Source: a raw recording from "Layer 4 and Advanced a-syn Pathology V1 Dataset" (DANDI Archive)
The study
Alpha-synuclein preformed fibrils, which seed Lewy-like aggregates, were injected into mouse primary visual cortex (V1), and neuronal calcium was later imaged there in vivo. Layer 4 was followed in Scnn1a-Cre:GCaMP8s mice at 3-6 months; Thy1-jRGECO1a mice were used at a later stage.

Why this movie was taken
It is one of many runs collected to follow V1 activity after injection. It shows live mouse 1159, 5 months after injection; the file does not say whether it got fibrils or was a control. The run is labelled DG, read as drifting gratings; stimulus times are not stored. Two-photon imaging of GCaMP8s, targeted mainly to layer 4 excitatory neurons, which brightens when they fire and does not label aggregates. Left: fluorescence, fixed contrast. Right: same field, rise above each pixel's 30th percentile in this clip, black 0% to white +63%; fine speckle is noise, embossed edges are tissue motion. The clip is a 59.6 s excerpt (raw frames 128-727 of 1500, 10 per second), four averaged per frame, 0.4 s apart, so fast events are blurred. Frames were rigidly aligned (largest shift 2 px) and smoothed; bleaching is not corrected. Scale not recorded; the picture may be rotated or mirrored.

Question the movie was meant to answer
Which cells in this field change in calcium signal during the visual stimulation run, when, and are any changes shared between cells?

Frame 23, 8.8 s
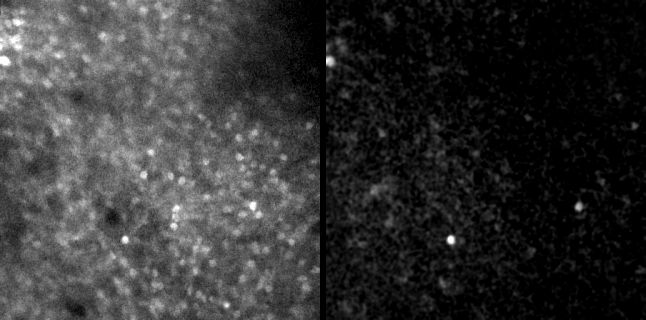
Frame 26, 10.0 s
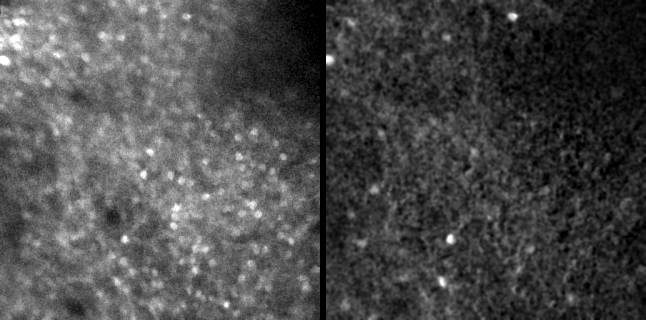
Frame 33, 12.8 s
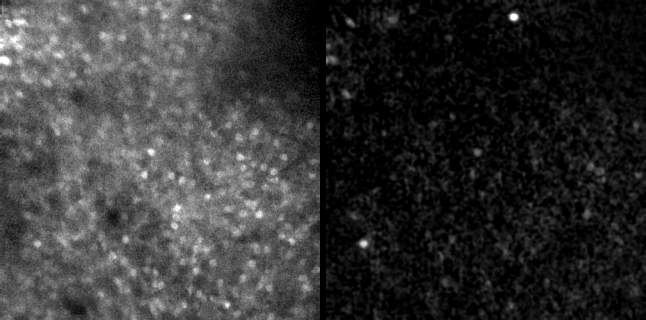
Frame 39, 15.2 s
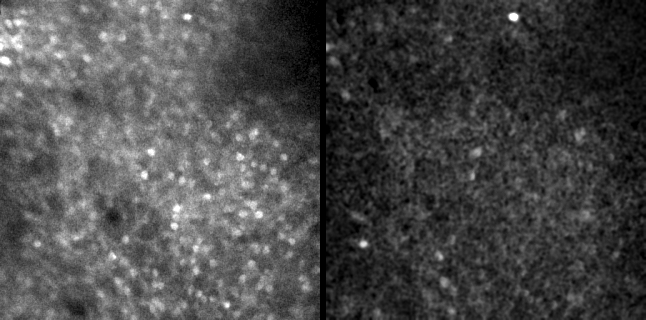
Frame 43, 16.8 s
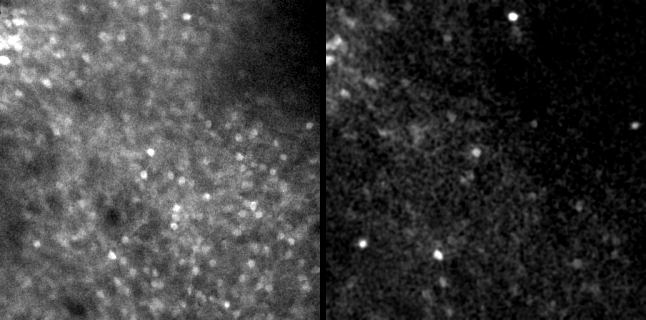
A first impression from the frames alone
A right-hand cluster neuron may fire on a 16 s super-cycle of four 4 s steps. The notes treat the 8.4/20.4/24.8 s burster and the 36.4/40.4 s pair cell as different neurons. In the contact sheets they fall on the same site, and a weak spot is also there at 52.4 s. Merged, the bouts fall near 8.4, 20.4, 24.8, 36.0-36.4, 40.4 and perhaps 52.4 s. Gaps alternate at about 12 and 4 s, so events recur near 16 s (8.4 to 24.8 to 40.4; 20.4 to 36.4 to 52.4). A shared 4 s rhythm alone does not predict this. One inferred explanation is an ordered grating sequence in which the cell prefers two successive directions, or opposite directions half a sequence apart. The expected events at about 4.4 and 56.4 s are not evident, so chance remains possible with so few bouts.

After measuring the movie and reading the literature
One neuron's repeats fit 32 s, not 16 s
A single visual cortex neuron does flash at about 8, 20, 25, 36, 40 and 52 seconds, but the claimed 16-second cycle is within chance; a 32-second repeat fits this cell better and is weakly present in 16 of 119 other regions, which might mean a fixed list of grating stimuli, but no stimulus log exists to test that.

Two decisive tests cannot be run: the stimulus log is not stored, and only 600 of 1500 raw frames are in the clip. Within the clip, the 16 s claim fails.

The observation itself is largely real. Spot centroids in 11 of 11 bout frames agree within about 2 px, and the frames show one compact soma. All six bouts stand 4.4-7.4 noise units above baseline after neuropil subtraction. Residual motion is at most 0.4 px and does not follow the trace.

The list is incomplete, however. The cell also fired at 1.6 s, more strongly than at 36 or 52.4 s, at 16.8 s and weakly near 28-30 and 44.8 s. The six chosen bouts give p 0.008 for 16 s, but adding 1.6 s gives 0.076, or 0.23 allowing other lags. On the whole trace 16 s is no better than 12 or 20 s (p 0.19-0.27), and 10 of 119 other regions recur at 16 s where chance gives 6 (p 0.154).

A 32 s repeat fits better. The cell's autocorrelation is 0.59: bouts at 8.4 and 20.4 s return at 40.4 and 52.4 s, while those at 1.6 and 24.8 s do not. Without this cell, 16 of 119 regions recur at 32 s (p 0.006); in the same mouse's second grating run 14 of 120 (p 0.046); in its spontaneous run 10 of 120 (p 0.125). The peak survives changes of baseline, so the 30 s window did not create it.

Against it: the cell's corrected p is 0.043-0.058, and 0.26 without high-pass filtering, which also removes the population peak; the second run's corrected p is mostly 0.14-0.41; 20 s is raised too; 103 of 119 regions show nothing individually; three other mice are negative. The 59.6 s excerpt spans 1.86 periods, so excerpting could have produced the alignment by chance. Averaging four frames blurs onsets by 0.4 s but cannot create a 32 s interval.

I therefore read this as an ordinary neuron, probably answering particular gratings with failures, in one mouse whose two grating runs may use a list of about 32 s (55%). Evoked cause, fixed order and tuning are inferred. Most layer 4 neurons answer gratings (PMC7092962), and eight-direction designs are common, though the nearest one was shuffled (PMC6971207). Nothing biological is new, and nothing bears on synuclein because the injection is unknown.

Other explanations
1. True 16 s super-cycle or intrinsic oscillator. For: selected bouts align, p 0.008. Against: 4.4 and 56.4 s bouts missing, extra bouts at 1.6 and 16.8 s, 12 and 20 s equally high, full-trace p 0.19-0.27, 10 of 119 other regions, p 0.154. 8%.
2. Opposite directions half a 32 s list apart (reader's second form). Compatible with 32 s, but each pair has 3 of 4 expected bouts (4.4 and 56.8 s absent) and there is no population excess at 16 s. Untestable without log. 15%.
3. Random order with chance alignment. For: fewer than two periods, marginal corrected p, three mice negative, lost without high-pass. Against: 16 of 119 and 14 of 120 regions in two runs. 40%.
4. Arousal or locomotion bouts. Could shape clusters; not measured; frame mean was removed. 10%.
5. Motion, focus, neuropil, or two merged cells. Checks argue against. Under 3%.
6. Alpha-synuclein effect. Injection unknown, no control; untestable.
Rivals overlap, so figures do not sum to 100.

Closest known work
Nearest opened: PMC6971207 (opened passages): V1 imaging in Scnn1a-Cre layer 4 and Emx1 mice; eight grating directions, 3 s each with 5 s gray, pseudo-random within blocks, repeated six times. Same: gratings, eight conditions, a Scnn1a layer 4 group. Differs: shuffled order, which would not give a fixed cycle; endoscope for layer 4.
PMC7092962 (opened passages): nearly all layer 4 neurons respond to drifting gratings in mouse V1. Differs: 16 directions, 6.5 s with 13 s blank; no recurrence analysis.
PMC8397766 (abstract only): V1 grating responses stable across sessions.
PMC8643497 (opened passages): fibril-seeded mice, cortical calcium imaging, hyperreactivity. Differs: striatal seeding, S1; no grating timing in the passages read.
What is left as new: nothing biological; only a guess about this dataset's unlogged stimulus period.

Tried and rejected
Two merged cells. Motion or neuropil. First 3-MAD threshold on an unflattened trace (3 frames only). Cycle-maximum population vectors: no 16 s excess, weak 32 s (p 0.028). Cycle-amplitude permutations of the cell: 16 s p 0.039-0.80 depending on phase and neuropil factor, any-lag p 0.18-0.80; 32 s p 0.055-0.37, so that cruder test does not support 32 s either. 30 s baseline window as the cause of the 32 s peak: rejected, as it remains with linear, flat, 20 s and 50 s baselines. Aligning 4 s clocks across movies: clear ratio and p only in main and mouse 1101; low p in mouse 1004 is motion-like.

